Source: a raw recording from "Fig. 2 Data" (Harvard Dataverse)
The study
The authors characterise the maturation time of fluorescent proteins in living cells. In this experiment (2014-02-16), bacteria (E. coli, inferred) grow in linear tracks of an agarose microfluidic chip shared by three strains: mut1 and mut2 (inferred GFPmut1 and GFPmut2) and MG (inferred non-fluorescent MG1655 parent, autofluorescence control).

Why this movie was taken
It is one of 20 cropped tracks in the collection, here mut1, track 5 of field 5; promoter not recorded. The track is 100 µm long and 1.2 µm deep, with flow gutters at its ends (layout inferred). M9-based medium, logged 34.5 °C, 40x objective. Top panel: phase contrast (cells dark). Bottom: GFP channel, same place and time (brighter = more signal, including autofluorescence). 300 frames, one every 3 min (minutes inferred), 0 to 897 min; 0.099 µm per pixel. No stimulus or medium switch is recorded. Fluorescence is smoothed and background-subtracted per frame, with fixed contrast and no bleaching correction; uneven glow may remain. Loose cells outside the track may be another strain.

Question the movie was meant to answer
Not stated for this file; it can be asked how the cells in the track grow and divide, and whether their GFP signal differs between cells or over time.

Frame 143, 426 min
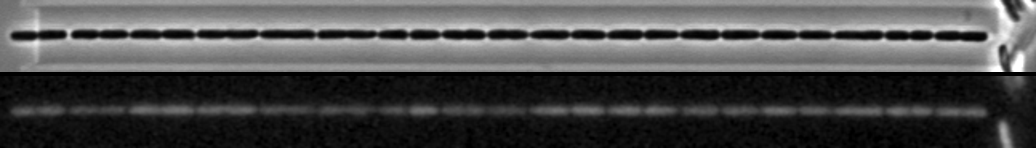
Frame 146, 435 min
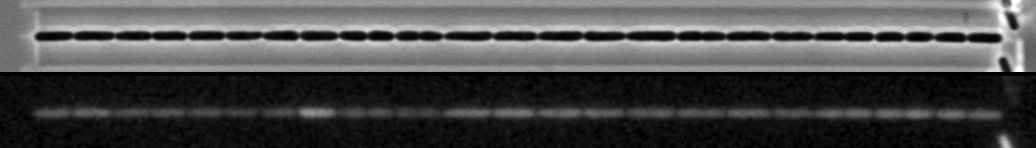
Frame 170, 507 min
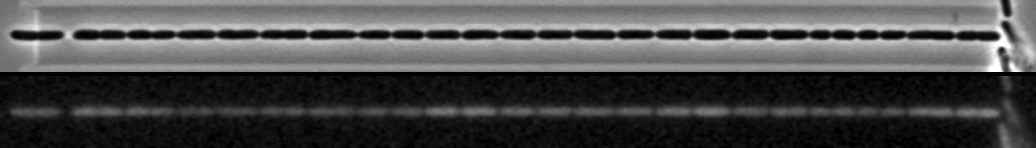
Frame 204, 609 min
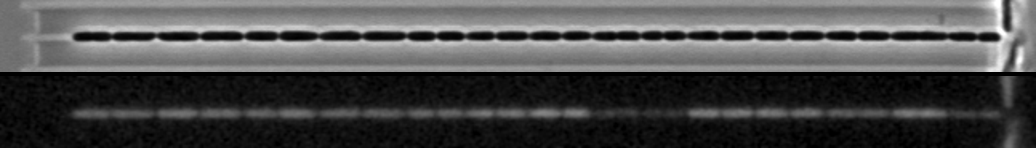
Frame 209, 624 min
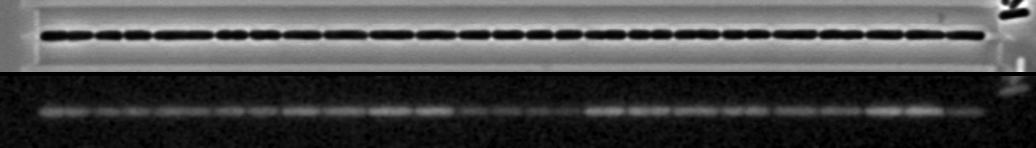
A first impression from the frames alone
Low GFP is inherited for generations, but single rods escape it abruptly, and the risen state lasted in one lineage and faded in another. Seen: dim rods yield dim daughters (two by 591, four by 609 min), yet one rod rose from 12 to 36 counts (408-435 min) while growing 1.8-fold with dim neighbours, another had risen by 639 min while its probable sister stayed dim, and a third rose at 804-828 min and gave four rods holding 25-35 counts to 879 min. The family that brightened at 735 min instead faded unevenly from 792 min. Known: stable GFP is diluted by growth, so a rise during elongation needs net new mature GFP. Inference: this could be bursts with variable duration, or switching between slow expression states. The six rises noted, in roughly 28 cells over about 27 doublings, give very roughly one per 130 cell generations. That rate rests on a non-exhaustive census.

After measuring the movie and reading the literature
Dim bacteria stay dim until a chance burst
In a growing line of bacteria, low green fluorescence often passes from mother to daughter for one or two generations and single cells then brighten two- to four-fold (14 rises in 505 divisions), much as expected if GFP is made in random bursts and thinned out by growth, although the cause itself was only modelled and not tested.

Three things limit this report. Weak switching between expression states was not simulated; gene copy number and a second reporter cannot be tested here; and the constant-burst model misses the upper tail of production in this track. The cause is therefore inferred.

The pattern itself is seen. All rods were linked through time, and links from cell length alone agree for 99.8% of cells. All four cases the first reader named are confirmed. The clearest goes from 15.3 to 44.5 counts in 24 min while elongating, with total signal up five-fold and noise near one count. Of two sisters born dim by 603 min, one leads to daughters of 41-45 and the other stays at 12-15. A fixed rule finds 14 rises in 505 divisions, more than the reader thought. Rises also occur in three other mut1 tracks and one mut2 track; the one no-GFP track has none by this rule and one by a looser rule. Inheritance lasts one or two generations: 23 of 51 dim-born cells had a dim-born mother, and correlation is almost gone by 99 min.

Dim cells are not clearly switched off. In main they make GFP at 0.88 of the mean rate (0.72-1.13 elsewhere), with no consistent drop when the mother was dim too. They are dim largely because they inherited little. Of five rises followed for 66 min, three with peaks near the population mean held and two with peaks near 50 counts fell. This fits return to the mean rather than two kinds of risen state, but five is few.

A model with about four random bursts per cycle, 15 min maturation and briefly shared cytoplasm reproduces the number of rises and the mother-daughter and sister correlations. Full on/off switching, at the two settings run, gives too much variation and too many rises. Against the burst model, production is more variable and skewed than it gives, 4 of 476 cycles exceed four times the mean, dim cells escape twice as often as modelled, and newborn sisters differ more. Larger bursts, extra gene copies or a slow drift in rate could add this.

The mut2 track shows less production memory than mut1 (sisters 0.30 vs 0.56-0.60). Faster maturation would do that in simulation, but one track is thin evidence.

Sisters' GFP parting within two generations is published (PMC7932692), as is inherited promoter activity in E. coli lineages (PMC10359894). The source paper could not be opened. The observation is sound; the biology looks ordinary.

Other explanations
Slow full on/off expression: at 33/33 min it gives concentration CV 0.51 vs 0.34, sister production correlation 0.82 vs 0.59, 8.7 rises per 100 divisions vs 2.6; at 15/30 min CV 0.56 and 11.5 rises. Dim-born production would be 0.62 vs 0.88 in main, but 0.72-0.80 in other mut1. Only two settings were run. About 4%. Weak or partial switching was not simulated: about 10%.

Slow smooth rate drift (33 min): mother-daughter production 0.43 vs 0.24, sister 0.78 vs 0.59; its rise count 2.6 does match, and its skew 1.27 fits main better than bursts alone. As sole cause about 4%; a part is possible.

Outsized bursts or copy-number jumps: would fit the excess upper tail in main. Not tested; promoter and gene location are not recorded.

Optics, smoothing, background, crop or tracking: single rods rise while touching neighbours in the same frame do not, so per-frame subtraction cannot make it; smoothing mixes neighbours and would weaken contrasts. Under 2%. Cropping to the track does limit fate data, as most risen cells leave.

Hidden memory after division: sister production correlation 0.59 exceeded 0.19 in an instant-separation model. Sister difference stays flat to about 15 min after the pinch; 9 min of shared cytoplasm brings the model to 0.59. The 9 min was chosen by scan, not measured.

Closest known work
PMC7932692 (Vashistha et al., eLife 2021), opened at passages; the nearest. Same: E. coli sisters imaged every 3 min, 34 min generation; GFP equal at birth and diverging to saturation within two generations. Differs: plasmid reporter, LB, no census of single-cell rises in the passages read. Left as new: only this rise census and the model comparison for this dataset.

PMC10359894 (Guet ... Cluzel, Front Microbiol 2023), opened at passages, a check. Same: E. coli lineages on patterned agarose with contiguous high or low relatives for several generations. Differs: induced mar operon on a plasmid, where inheritance exceeds random switching.

PMC6345792 (Sci Rep 2019), opened at passages, a check: theory of bursts of stable protein in lineage trees.

PMC6297224 (RpoS multi-generation pulses) and PMC4108355 (lac protein burst model): search abstracts only, not opened.

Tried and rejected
Bimodality: two Gaussian components beat one on BIC in all GFP tracks (three are best on the linear scale in main and one other), but a single gamma is not rejected, so this does not show two states. Position effect: neighbour correlation is low for distant kin, though groups with no shared ancestor are small (0.13 n=188, 0.03 n=160, -0.34 n=48, -0.56 n=40). Dim lineages locked low: no consistent loss in second-generation dim cells. MG relative sister differences are meaningless because its mean is zero after subtraction. Not run: weak-switching models, formal fitting, other maturation times above 15 min, relatedness of the four largest cycles, copy number, two-colour reporter.

